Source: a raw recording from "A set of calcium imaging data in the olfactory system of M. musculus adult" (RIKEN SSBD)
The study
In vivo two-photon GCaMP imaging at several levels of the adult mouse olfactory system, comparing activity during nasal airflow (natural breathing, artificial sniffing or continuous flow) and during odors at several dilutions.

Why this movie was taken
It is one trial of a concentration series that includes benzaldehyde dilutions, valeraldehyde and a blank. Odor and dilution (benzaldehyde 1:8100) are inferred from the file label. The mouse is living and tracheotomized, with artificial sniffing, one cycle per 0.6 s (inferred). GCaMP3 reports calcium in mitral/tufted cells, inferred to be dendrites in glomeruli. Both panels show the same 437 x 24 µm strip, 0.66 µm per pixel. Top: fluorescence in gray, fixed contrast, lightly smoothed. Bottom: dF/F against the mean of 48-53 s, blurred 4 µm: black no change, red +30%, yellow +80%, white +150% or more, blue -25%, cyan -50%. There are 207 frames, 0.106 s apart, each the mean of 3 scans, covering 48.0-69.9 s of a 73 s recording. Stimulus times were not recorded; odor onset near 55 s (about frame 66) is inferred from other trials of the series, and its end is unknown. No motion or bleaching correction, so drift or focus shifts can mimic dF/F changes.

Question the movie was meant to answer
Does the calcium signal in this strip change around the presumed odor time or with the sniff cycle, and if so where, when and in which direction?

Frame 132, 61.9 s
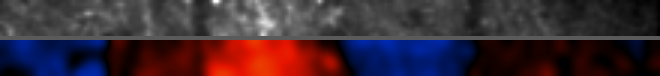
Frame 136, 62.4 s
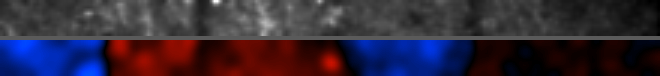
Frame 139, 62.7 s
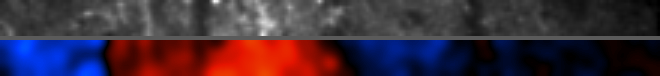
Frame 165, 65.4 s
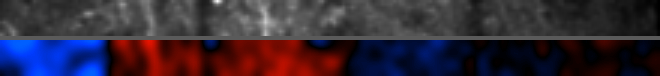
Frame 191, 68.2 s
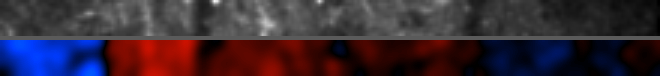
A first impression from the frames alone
The strongest responder locks at a flat floor about 20% below baseline and loses its sniff pulses for at least 8 s. Seen: after presumed odor end, calcium decays smoothly below baseline and stays near -20% to the last frame, without recovery or clear sniff pulses, while neighbors pulse. The border is the same one that bounded the response. From the notes: the blank ends within a few percent of the mean and the 1:2700 trial ends similarly. A flat floor suggests that tonic, airflow-driven calcium has been removed completely, so its depth may measure how much of this tuft's resting signal is ongoing input. Inference: sensory neurons adapted or depolarization-blocked by a high-affinity ligand, sustained presynaptic inhibition, or intrinsic afterhyperpolarization of mitral/tufted cells. Local bleaching is a weaker option because the response area is not selectively illuminated.

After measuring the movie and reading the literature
After odor, a glomerulus loses its sniff pulses
After a benzaldehyde smell lasting about six seconds, the most strongly responding glomerulus in this strip of mouse olfactory bulb falls well below its resting calcium level and shows almost no sniff-by-sniff pulses for about six seconds while its nearest neighbors keep pulsing; the same glomerulus did this to some degree in all four odor trials and not in the one blank, but the cause is untested.

The tests that would settle the mechanism cannot be run: no sensory terminals were imaged, airflow was never stopped, and stimulus times are unrecorded. What follows is one mouse and one trial per condition.

The glomerulus at the strip end responds most strongly to presumed benzaldehyde 1:8100. When odor apparently ends near 61.3 s, its calcium falls with a time constant of 0.45 s to about 31% below rest in the gray panel (about 20% in the color panel, which keeps detector offset), deeper than any pre-odor trough. Sniff pulses drop from 4.1% to 0.6%, within noise, while the three nearest glomeruli pulse at 7-17%. Up to a quarter of a normal pulse could hide there. From about 68 s the level and weak pulses begin to return, so 'without recovery' is slightly too strong.

Processing is an unlikely source. The movie averages three scans and is lightly smoothed, which could blur but not selectively remove 0.6 s pulses that neighbors keep. Smoothing can leak neighbor pulses across the border, which works against the finding. No pixels are clipped at black, motion is negligible, and both panels agree, though both come from the same data. The excerpt ends at 69.9 of 73 s, so full recovery is not seen within a trial. If files are in recording order, later trials start restored, which excludes bleaching.

By a strict criterion, this glomerulus becomes pulse-free below baseline in 4 of 4 odor trials and 0 of 1 blank. Across regions it is 6 of 20 odor region-trials and 0 of 5 blank, though the blank's end glomerulus is a weak control. Five of 6 large responses and 1 of 14 small ones are followed or accompanied by it, but four of those five are the same glomerulus.

The idea that the floor shows removal of ongoing input is partly supported. Deep floors are similar in 3 of 4 odor trials. In the fourth, the strongest odor, pulses vanish at only -15% and then recover above baseline. Depth is therefore not a fixed measure.

Temporary failure of sensory input is my preferred, untested cause, at about even odds: peak response is equal across benzaldehyde doses but collapses sooner at higher dose. Against it, much of the far region goes pulse-free under valeraldehyde without being excited, other glomeruli lose most pulses while only suppressed, and one large valeraldehyde response had not reached a pulse-free floor by the end. Bulbar inhibition remains a serious rival.

The nearest paper I opened, PMC4585128, reports peripheral habituation after longer odor. The several-second loss of air-driven pulses is what is left; the unread source may already plot it.

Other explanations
(1) Bulbar inhibition of the glomerulus (presynaptic GABA-B/dopamine, periglomerular or lateral), about 30%. For: G5 silent without excitation; G2 and G3 lose pulses when suppressed during odor. Against: must outlast odor by 6-8 s and nearly abolish pulses in one glomerulus while neighbors are at or above baseline.
(2) Mitral/tufted afterhyperpolarization or calcium-extrusion overshoot, about 10%. For: follows large responses, falls fast below baseline. Against: G5; shallow G1 dip after 1:300.
(3) Lingering odor acting as receptor antagonist or inverse agonist, about 5%. For: G5. Against: the same odors first excite G1 strongly.
(4) Indicator or optics, under 5%. Bleaching: file 28 ends at 0.165, file 29 starts at 0.262 with 4.6% pulses; file 27 ends at 0.166, file 28 starts at 0.236 with 4.1% pulses, if file numbers follow recording order. Motion at most 0.1 px. Acid quenching would dim but not remove pulses.
(5) Airflow stop: excluded, neighbors pulse at the sniff rate.

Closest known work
Nearest: PMC4585128 (opened, passages): GCaMP2 glomeruli in anesthetized mice; after 30 s odor, later responses fall to 70% at 1 min and recover by 6 min, attributed to sensory neuron adaptation. Same: reduced drive to the same glomerulus after odor. Differs: test-odor responses and 30 s exposure; passages read do not describe below-baseline calcium or lost air-driven pulses. What is left as new: a several-second pulse-free floor after about 6 s of odor.
PMC11908152 (opened, passages): non-monotonic mitral/tufted glomeruli, commoner in sensitive ones, explained by inhibition; passages concern responses during odor.
PMC6597857 (opened, passages): artificial inhalation, phasic suppression at 0.25 Hz; cites about a third of mitral/tufted cells suppressed by odor.
PMC8369031 (opened, passages): review; a sensitive sensory neuron shows paired-pulse attenuation at 2 s, recovering in 4 s.
PMC4672005, PMC3610170, PMC5890244, PMC8127944 (opened, passages): nothing matching in the passages read.
PMC3761593 (odor afterimage): not available.

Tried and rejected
Bleaching (later files restored). Motion or focus. Repeated or frozen frames. Black clipping (none). Airflow stop. 'Same floor at every dose' (fails for 1:300). 'Only after strong excitation' (G5 in Val 1:100). 'Always after a strong response' (G4 after Val not within the excerpt). One script failed part-way and was rerun. The color panel is nonlinear at large changes and was used only for small ones. The blank is not a clean null: G1 rises 22-28% at 56-60 s, ends at -7 to -2%, and its pulses are irregular (1.4 Hz peak at 62.8-66.3 s; minimum 1.65% against noise 7.85%), so its G1 pulse test is weak; its baseline brightness is 1.4-1.6 times that of the other files in every region.

